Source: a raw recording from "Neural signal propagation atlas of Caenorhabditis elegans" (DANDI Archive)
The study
The authors stimulate head neurons one at a time with light while imaging calcium across the head, to measure how activity passes between neurons and compare this with the anatomical wiring.

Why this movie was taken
It is a 59 s excerpt from one of many recordings (113 wild-type-background animals, up to 40 min each, a mostly randomly selected target about every 30 s) collected to build the atlas. It was not chosen for what it shows. Worm 5 is an immobilized, awake L4, strain AML462, with nuclear GCaMP6s (brighter = more calcium) and the light-activated actuator GUR-3/PRDX-2 in its neurons. Small spots are neuronal nuclei; much larger blobs are probably not neurons. Left: fluorescence. Right: dF/F against the first 7 s, orange up, blue down, saturating at ±66%, each frame averaged with the previous one. Two-photon pulses: 7.5-8.0 s at RIG (ring 74% from left, 56% from top of each panel) and 38.2-38.7 s at an unidentified neuron (86%, 32%). The ring appears 3 s before a pulse and is red during it. Spinning-disk maximum projections, 2 volumes/s, no motion or bleaching correction: movement gives paired orange and blue edges, and a flash only during a pulse may be artefact. Scale and orientation unknown.

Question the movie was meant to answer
Does calcium change in the targeted neuron or in others after each pulse, and if so where, when and in which direction?

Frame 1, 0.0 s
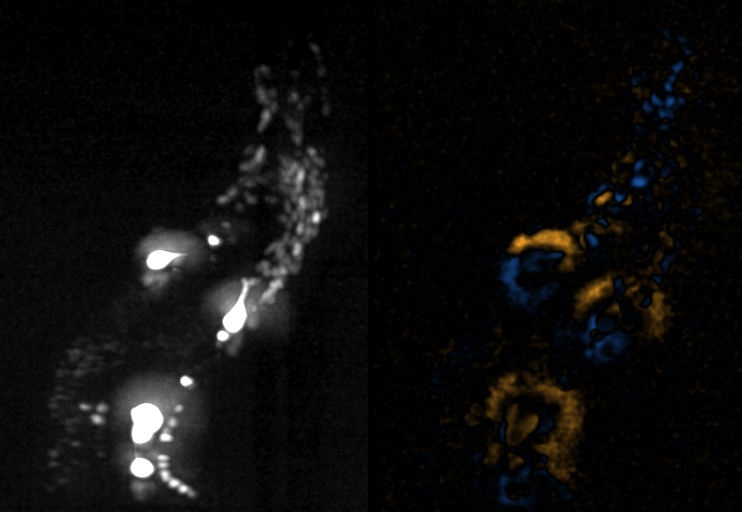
The worm's head ganglia are at rest before any stimulus, in an awake, immobilized L4. The small spots are neuronal nuclei, crowded into a long, curving cluster that is probably the ganglia around the nerve ring, with sparser nuclei toward one end of it and a separate group beside the largest bright bodies. These neurons signal through chemical synapses, gap junctions and released neuropeptides. *C. elegans* neurons mostly use graded potentials, in which depolarization opens voltage-gated calcium channels. GCaMP6s reports the calcium that reaches the nucleus, so it is a slowed, smoothed readout, and a steady dim nucleus need not be a silent one.

The two-photon pulse will excite GUR-3/PRDX-2 in RIG, a ring interneuron at the end of the dense cluster nearest the elongated bright body. It tests whether RIG's calcium rises and whether partners follow, up or down, directly or through other cells.

For now there is no pulse, and no calcium change can be read. The rims of gain and loss around the large, probably non-neuronal bodies and the low nuclei at the sparse end most likely reflect depth sampling, because this first volume has no earlier one to be averaged with. Only the side branch, with gains and losses side by side, suggests a small local shift.

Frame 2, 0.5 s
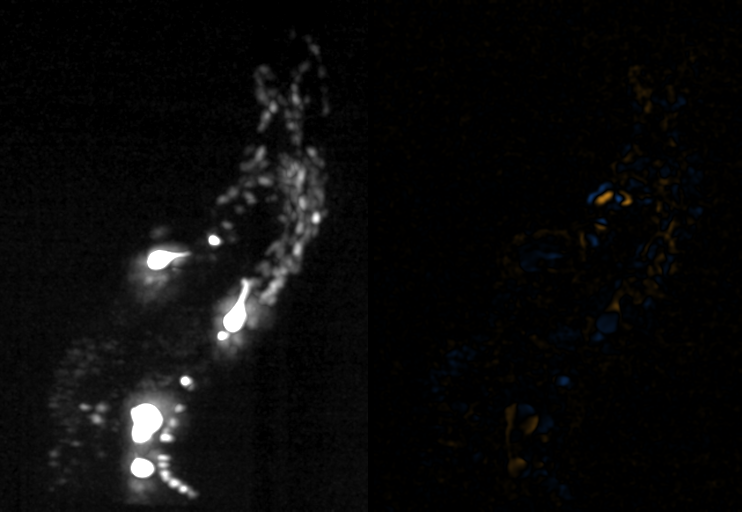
The head neurons are still at rest, and nothing in this half second looks like a calcium event. The broad rims around all three large bright bodies collapse at once while the bodies stay in place, and nuclei at the sparse end of the ganglia that were dim or missing now appear. Nuclear GCaMP6s is probably too slow to change so sharply in so many unrelated cells together. Successive volumes more likely sample slightly different depths, perhaps because the scan reverses, and this is the first panel in which two volumes are averaged and the difference cancels.

What remains is weak. A few nuclei in the side branch of the cluster keep adjacent gains and losses in both frames, which fits a small shift in their position relative to baseline. RIG shows no distinct change, as expected 7 s before its pulse.

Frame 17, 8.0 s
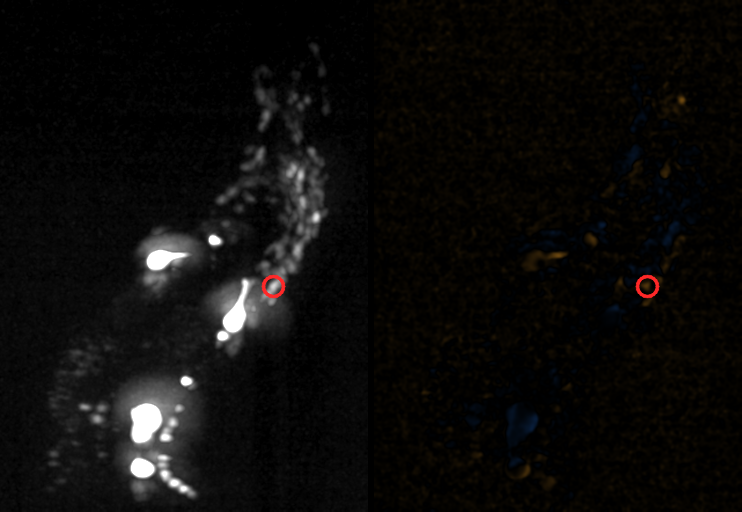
RIG has just received its two-photon pulse, and its calcium has not yet clearly risen. The nucleus jumps by about 30% in the volumes labelled 7.0 and 7.5 s, exactly those in which the empty background also brightens, then falls to about 13% above baseline at 8.0 s. A flash that drops as the light ends fits fluorescence excited by the pulse better than calcium. This does not mean stimulation failed: GUR-3/PRDX-2 must first depolarize the cell, probably through peroxide-dependent signalling, and calcium must then build up in the nucleus and bind GCaMP6s, which can take seconds.

No partner response can be claimed yet. A nucleus at the sparse end brightens, but its rise begins at about 6 s, before the light, so it is probably spontaneous. Otherwise the ganglia show only small, changing fluctuations before the pulse and no sustained, coordinated event.

The haze around the large bodies expands and contracts in alternate volumes, so depth sampling, rather than the bodies themselves, explains it.

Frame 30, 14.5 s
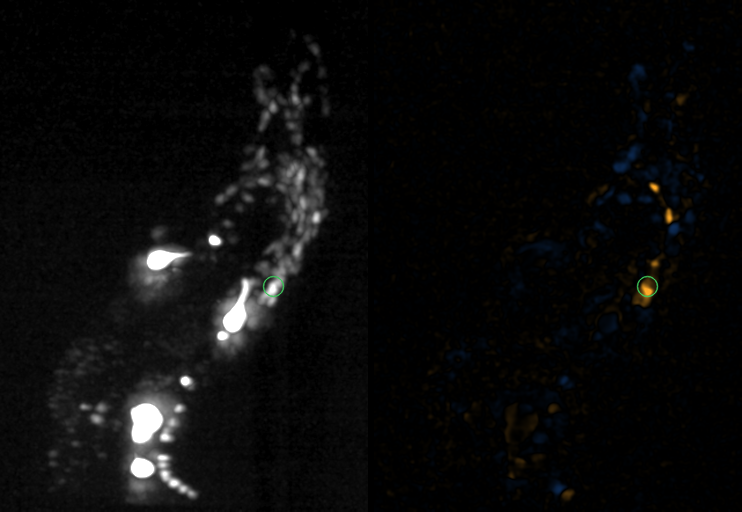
RIG has responded to its pulse with a sustained rise in nuclear calcium. It climbs from about 8.5 s, is some 40% above baseline by 10 s and peaks near 60-70% at 13.5 s, long after the light ended. This fits gradual depolarization through GUR-3/PRDX-2, followed by slow calcium entry to the nucleus, and makes a brief light artefact unlikely. An adjoining nucleus follows from about 11 s and reaches about 40%. Its own delay argues against simple blur. It could be RIG's left-right partner, another coupled cell or a cell reached by stray light.

Further along the dense cluster, two nuclei leave baseline together at about 10.5 s and gain some 70% by 13 to 14 s; a third, nearer RIG, begins at about 12.5 s. They lag RIG by 1 to 2 s or more. RIG is described as a hub with many gap junctions and varied outputs [PMC11651592], so spread from it is plausible, but spontaneous activity remains possible.

Other nuclei fall. The patch where the side branch meets the sparse end loses about a third, and several dense-cluster nuclei begin to dim at 12 to 14 s, possibly through inhibition.

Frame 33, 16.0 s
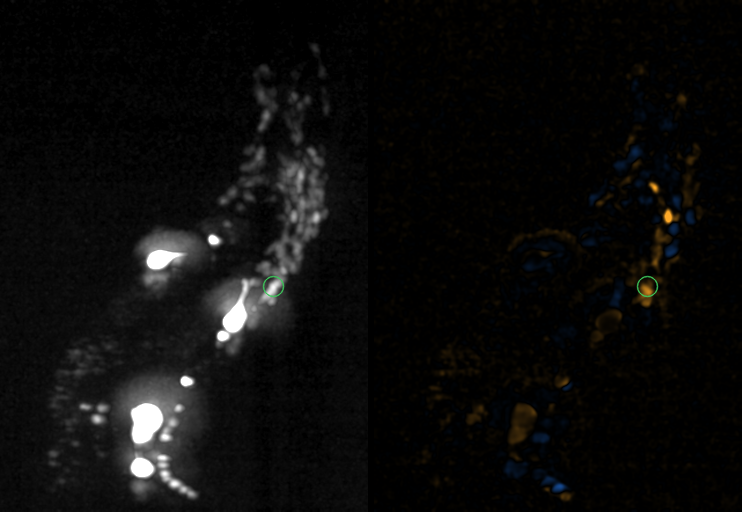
RIG's calcium remains raised 8 s after its pulse ended, at about 50% above baseline and a little below its peak at 13.5 s. Some calcium may already be cleared, but the cell clearly stays active. The adjoining nucleus and the two nuclei further along the dense cluster stay raised too, which favours lasting activity in those cells, though not proof that RIG drives it.

Alongside the responders, four dense-cluster nuclei have now dimmed as whole nuclei by some 15 to 30%, without moving. This looks like calcium falling in cells that were tonically active, perhaps through inhibition.

At 16.0 s the side branch is tugged by a fraction of a nuclear width, while the large bodies hardly move. A local contraction in this awake worm would do this. The paired gains and losses that appear along the side branch therefore cannot be counted as spreading activity. The third nucleus, between RIG and the responders, had risen before the tug, so displacement does not explain it.

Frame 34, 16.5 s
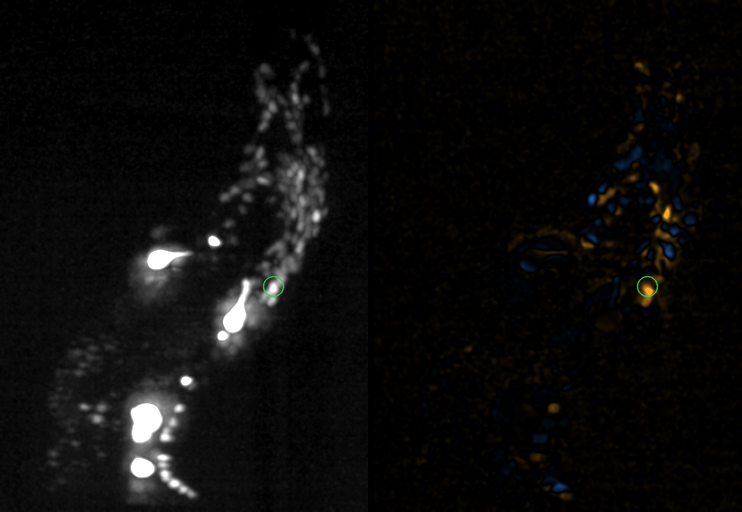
RIG is still holding its raised calcium about 8.5 s after the pulse, roughly 50% above baseline; half a second is too short to show any trend against the scatter between volumes. The adjoining nucleus stays raised with it. A lasting elevation would fit continued depolarization after GUR-3/PRDX-2 activation, but slow removal of calcium from the nucleus and slow GCaMP6s unbinding probably prolong it too.

The two responding nuclei further along the dense cluster also remain raised, with no clear new cell joining them, and the dimmed nuclei beside them stay low.

The tug on the side branch continues and now reaches into the dense cluster. The fine, paired gains and losses that spread through both are too mixed in sign and too closely spaced to count as excitation or inhibition of particular neurons. The large bodies stay put, so this is local tissue movement rather than a shift of the whole head.

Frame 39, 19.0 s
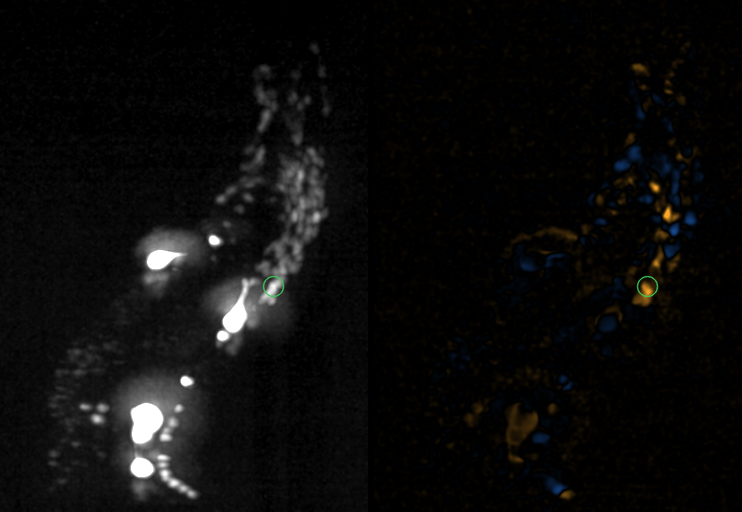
RIG is holding its raised calcium, about 50% above baseline 11 s after the pulse. The adjoining nucleus has kept climbing to match it, and the two responders further along the dense cluster stay 70 to 100% above baseline. The useful moment is 17.5 to 18.0 s, when the side branch settles and most paired gains and losses fade. These gains stay compact and strong through that lull, which makes lasting calcium elevation more convincing than movement. The movie still cannot show that RIG drives the responders.

The losses survive the lull too. Four dense-cluster nuclei are down by about a fifth to two fifths, and the patch where the side branch meets the sparse end by about a third. Their neighbours keep their brightness, so bleaching is unlikely, and lasting displacement is too small. In the separate group beside the largest body, two small nuclei rise and two fall over the same seconds. The head neurons have therefore divided into raised and lowered sets, through circuit signalling from RIG or a coincident spontaneous change of state.

By 19.0 s some mixed-sign pattern returns, probably with renewed small movement. The largest body flips from loss to gain, more likely through sampling than calcium.

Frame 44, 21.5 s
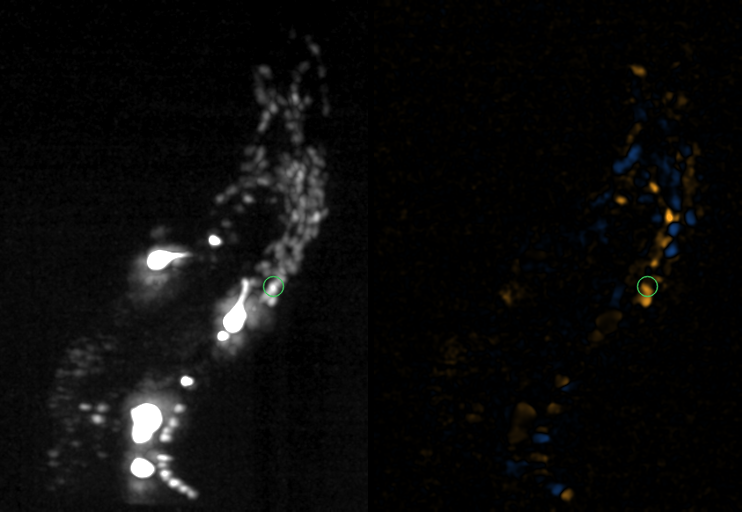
RIG is still holding raised nuclear calcium 13.5 s after its pulse, close to 50% above baseline, with no trend beyond the scatter between volumes. The adjoining nucleus and the two responders further along the dense cluster also stay raised. Slow GCaMP6s unbinding alone is an unlikely explanation for an elevation this long; continued calcium entry, through lasting depolarization or lingering GUR-3/PRDX-2 signalling, probably contributes.

By 21.0 to 21.5 s much of the fine mixed-sign pattern fades in the side branch. A short chain of gains between the responders and RIG outlasts it and contains the third riser, now about 60% up, so it reports activity rather than movement. The steady losses right beside it are whole nuclei that keep their positions while growing dimmer, which a lasting displacement would not produce.

The low patch where the side branch meets the sparse end has lost about 45%, consistent with reduced activity. A nucleus near the tip of the sparse end has also risen modestly since about 16 s, well after RIG, and may be spontaneous.

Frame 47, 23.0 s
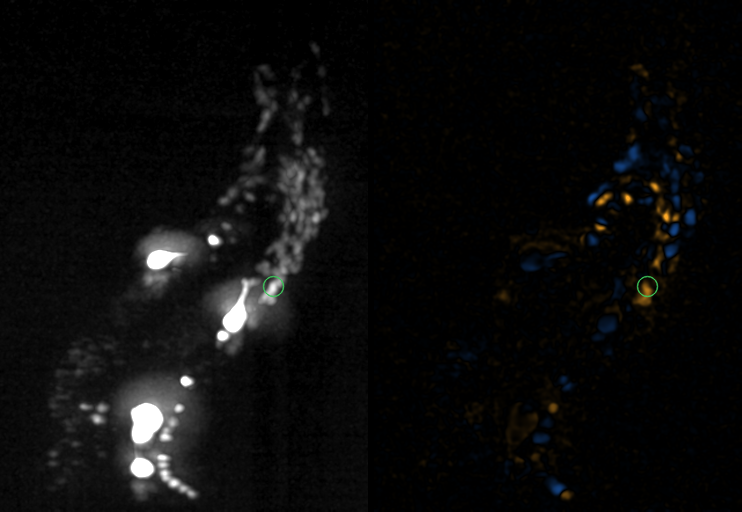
RIG is still about 50% above baseline 15 s after its pulse. Its gain and that of the adjoining nucleus look stronger at 22.0 to 22.5 s and weaker at 23.0 s, but such swings recur between alternate volumes and cannot be read as calcium returning or being cleared.

The side branch is tugged again from 22.0 to 23.0 s, some 6 s after the last time. Its nuclei suddenly gain signal with losses directly alongside, and the bright body nearest them acquires faint opposite edges without measurably moving. A small local contraction in this awake animal would explain the pattern better than several neurons being excited while their immediate neighbours are inhibited.

The responders further along the dense cluster remain raised, and the compact losses beside them persist at about a quarter to two fifths below baseline through the tug. The low patch where the side branch meets the sparse end also persists, so reduced activity in both groups remains likely.

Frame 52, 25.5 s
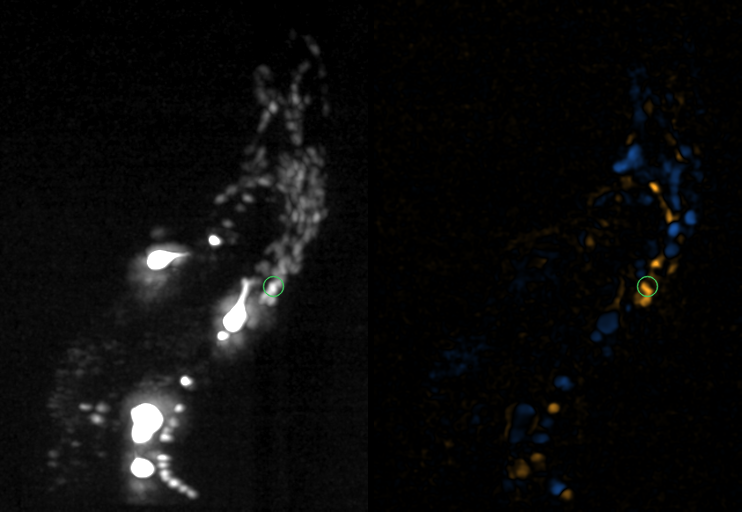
RIG still holds raised nuclear calcium 17.5 s after its pulse, at about 50% above baseline, with the adjoining nucleus alongside it. Continued depolarization or lingering GUR-3/PRDX-2 signalling probably still feeds calcium entry.

The side branch returns close to baseline by 24.0 to 24.5 s, its gains and losses fading together, which supports a brief local movement there rather than neuronal excitation.

The responders further along the dense cluster outlast this settling. So does a row of compact losses beside them, now 30 to 45% below baseline and still deepening. These nuclei dim as wholes, in place, in a part of the ganglia that has barely moved, so reduced calcium in particular neurons is the best reading. One on the outer edge of the cluster began as one of its brightest nuclei, as a tonically active cell would. Inhibition downstream of RIG could lower them, but so could a spontaneous shift of network state. The patch where the side branch meets the sparse end has lost about half its signal.

The largest body turns from gain to loss again, without relation to RIG.

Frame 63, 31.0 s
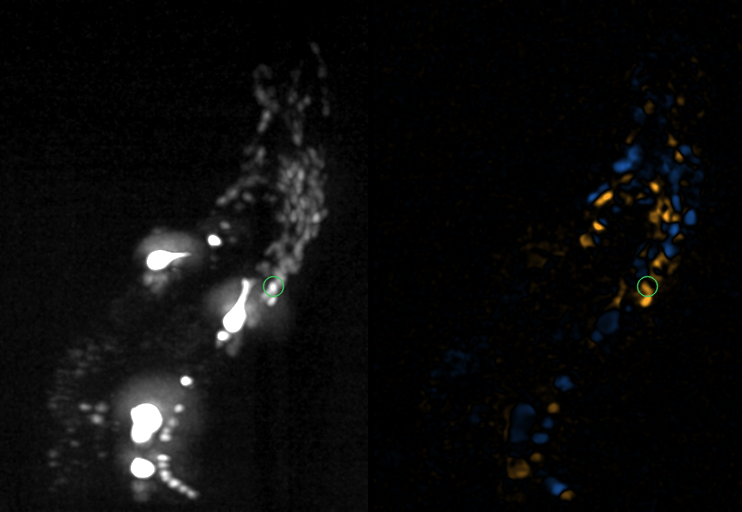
RIG still holds raised nuclear calcium 23 s after its pulse but is slowly declining, averaging about 43% above baseline in this interval against about 50% ten seconds earlier. The adjoining nucleus moves the other way, climbing to an average near 65%. Their diverging courses show that they are separate cells, so blur from RIG is not the main source of the adjoining signal.

Around 26.5 s the side branch sits close to baseline. The responders further along the dense cluster and the compact losses beside them remain, at about 70 to 100% above and 30 to 50% below baseline, so lasting changes of both signs in those neurons are now well supported.

By 30.0 to 31.0 s side-branch nuclei gain strongly with losses directly alongside, much as at 16 and 22 to 23 s. Tugs this regular suggest a rhythmic local contraction rather than late recruitment by RIG. A dim nucleus near where the dense cluster meets the sparse end is also gaining. The low patch where the side branch meets the sparse end persists throughout.

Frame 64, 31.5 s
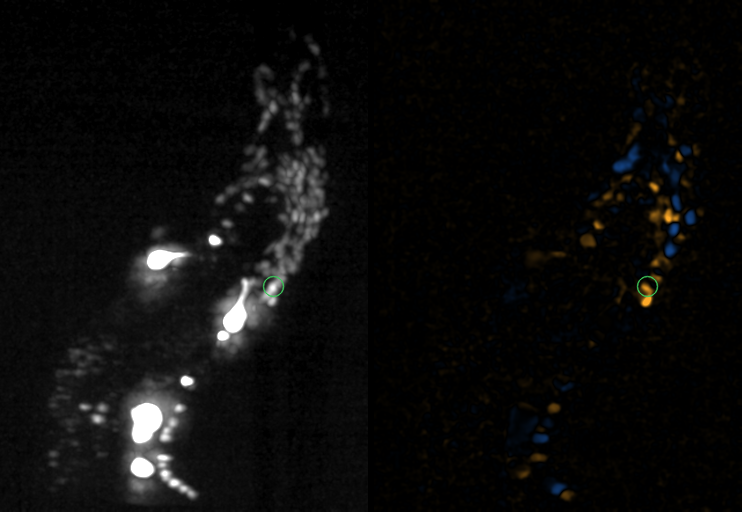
RIG still holds raised nuclear calcium 23.5 s after its pulse. Its gain is compact and the adjoining nucleus is also bright; a half-second step cannot show whether RIG's slow decline continues.

The side branch is settling again. Its gains and their neighbouring losses shrink together. A change of both signs reversing this quickly fits a brief displacement better than calcium, which GCaMP6s would report leaving more slowly.

The responders further along the dense cluster and the compact losses beside them outlast the settling, as does the low patch where the side branch meets the sparse end. Lasting excitation and reduced activity therefore remain the likelier readings there, and no new cell clearly joins.

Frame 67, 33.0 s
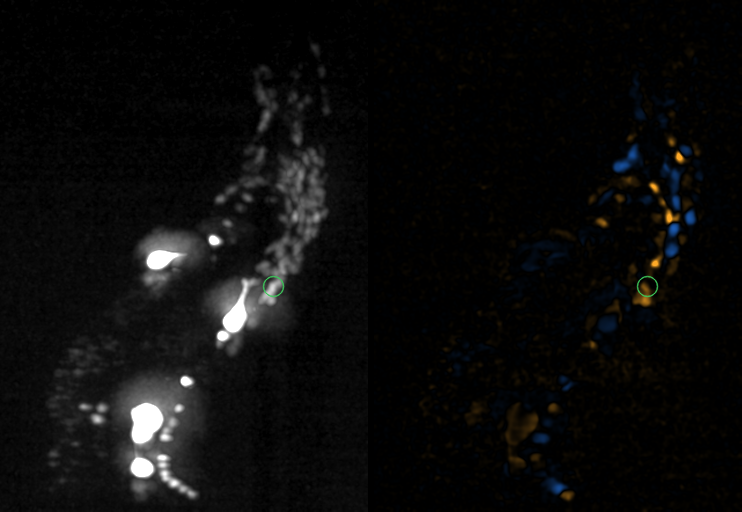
RIG still holds some raised nuclear calcium 25 s after its pulse, averaging just under 40% above baseline, which continues a slow decline from its early peak. The sharper dip at 33.0 s, shared with the adjoining nucleus, falls in one volume while the large bodies change in opposite directions, so depth sampling probably adds to it. The adjoining nucleus is otherwise near its highest level.

The nucleus between RIG and the responders is strong here, but it has been raised since about 13 s and is not a late recruit. The dim nucleus near where the dense cluster meets the sparse end is different: it has climbed since about 15 s and now roughly doubles its starting brightness. It could be a slow downstream or spontaneously active cell; because a nucleus touching it is losing signal, displacement is not excluded.

The responders further along the dense cluster, the losses beside them and the low patch at the side-branch junction persist. Side-branch gains keep weakening, which supports a brief tug.

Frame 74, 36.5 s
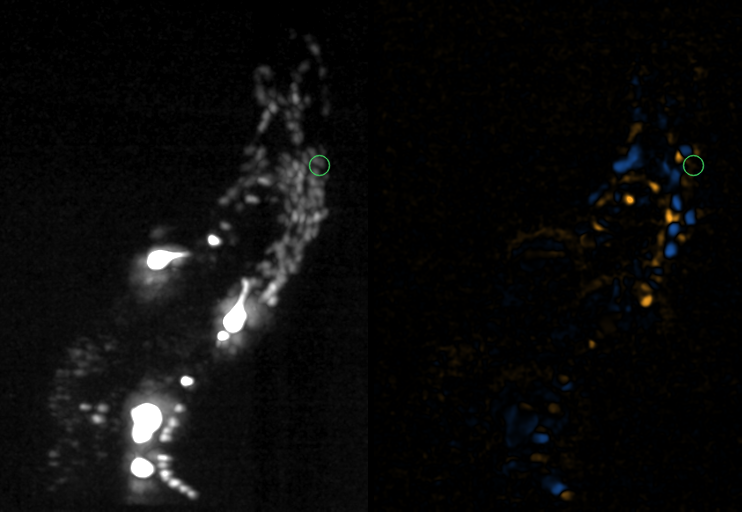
RIG is returning toward rest 28.5 s after its pulse. Its gain averages about 30% above baseline here and is near 25% by the end, while the adjoining nucleus stays around 70%, its highest level. The signal has thus passed from RIG to its neighbour because RIG's calcium is being cleared, not simply because of movement.

At 36.5 s the side branch is tugged again, about 6 s after the last time: its nuclei brighten with gains and losses nearby.

The gain between RIG and the responders fluctuates but persists, as do the responders themselves, their neighbouring losses and the low patch at the side-branch junction. A small nucleus near the elongated body begins to rise at about 33 s, with no pulse to explain it, so some of this activity is probably spontaneous or indirect.

The next target, on the edge of the dense cluster near the sparse end, has not been stimulated and sits near baseline. Close by, one nucleus has more than doubled and another has lost about 40%, so any response must be judged against this pre-pulse state, not only the first 7 s.

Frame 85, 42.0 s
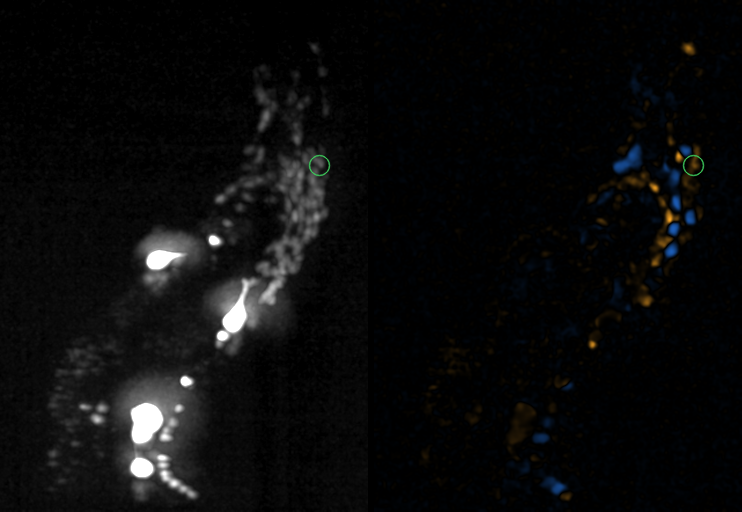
The second target has been stimulated and may be starting a slow calcium rise, but it is not yet a convincing response. Its faint gain during the pulse comes with a general background rise, so pulse light could explain it, and by 40.0 s the nucleus is back near baseline. A small gain then appears at 41.0 s and is slightly stronger at 42.0 s, 3 s after the light ended. That delay resembles RIG's, as expected if GUR-3/PRDX-2 depolarizes the cell gradually, but the amplitude is much smaller and neighbouring gains could include displacement.

A nucleus at the tip of the sparse end also rises from 40.0 to 42.0 s. It is a candidate downstream cell, though nuclei there have come and gone before.

The main responder, the compact losses and the low patch at the side-branch junction persist across the pulse, so they do not depend on it. The side-branch gains at 37.5 s fade quickly, probably another small movement. Near RIG, the remaining gain lies mostly in the adjoining nucleus and fluctuates, weaker at 42.0 s; RIG itself may be nearing rest.

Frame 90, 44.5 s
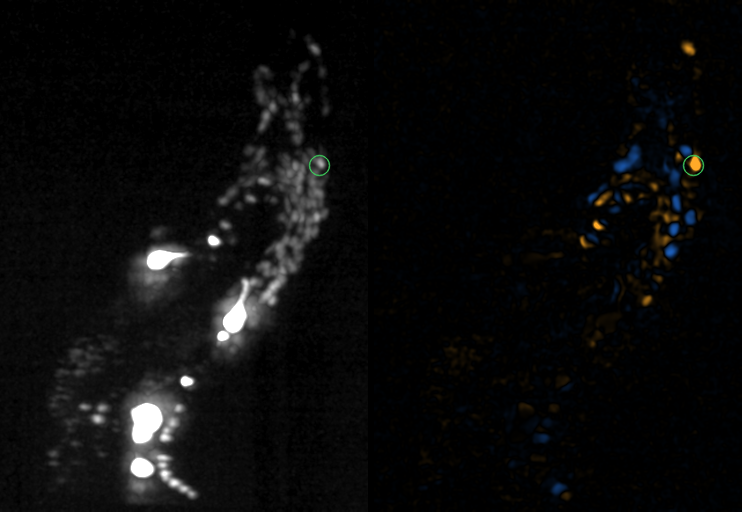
The second target has now responded: its nuclear calcium climbs from about 50% above baseline at 42.0 s to about 2.5 times its resting brightness at 43.0 s and 3.5 times by 44.0 to 44.5 s, almost 6 s after its light ended. The nucleus also stands out in the raw fluorescence, and its immediate neighbours do not gain with it, so displacement is excluded as the main cause. The delay is consistent with gradual depolarization through GUR-3/PRDX-2 and slow nuclear calcium entry, and rules out a flash artefact. The small amplitude at 42.0 s was the early part of the rise.

The nucleus at the sparse tip stays at roughly twice its starting brightness, its dip at 43.0 s being confined to one of the alternating volumes. It remains a candidate partner, but its rise began about a second before the target's and could be spontaneous or independently evoked.

Both responders to RIG's pulse, steady for 30 s, now start to fall, as does RIG's adjoining nucleus. The coincidence with the target's rise is suggestive, but their own activity may simply be ending. Side-branch gains and adjoining losses from 43.5 s reflect another tug, while the compact losses and junction patch persist.

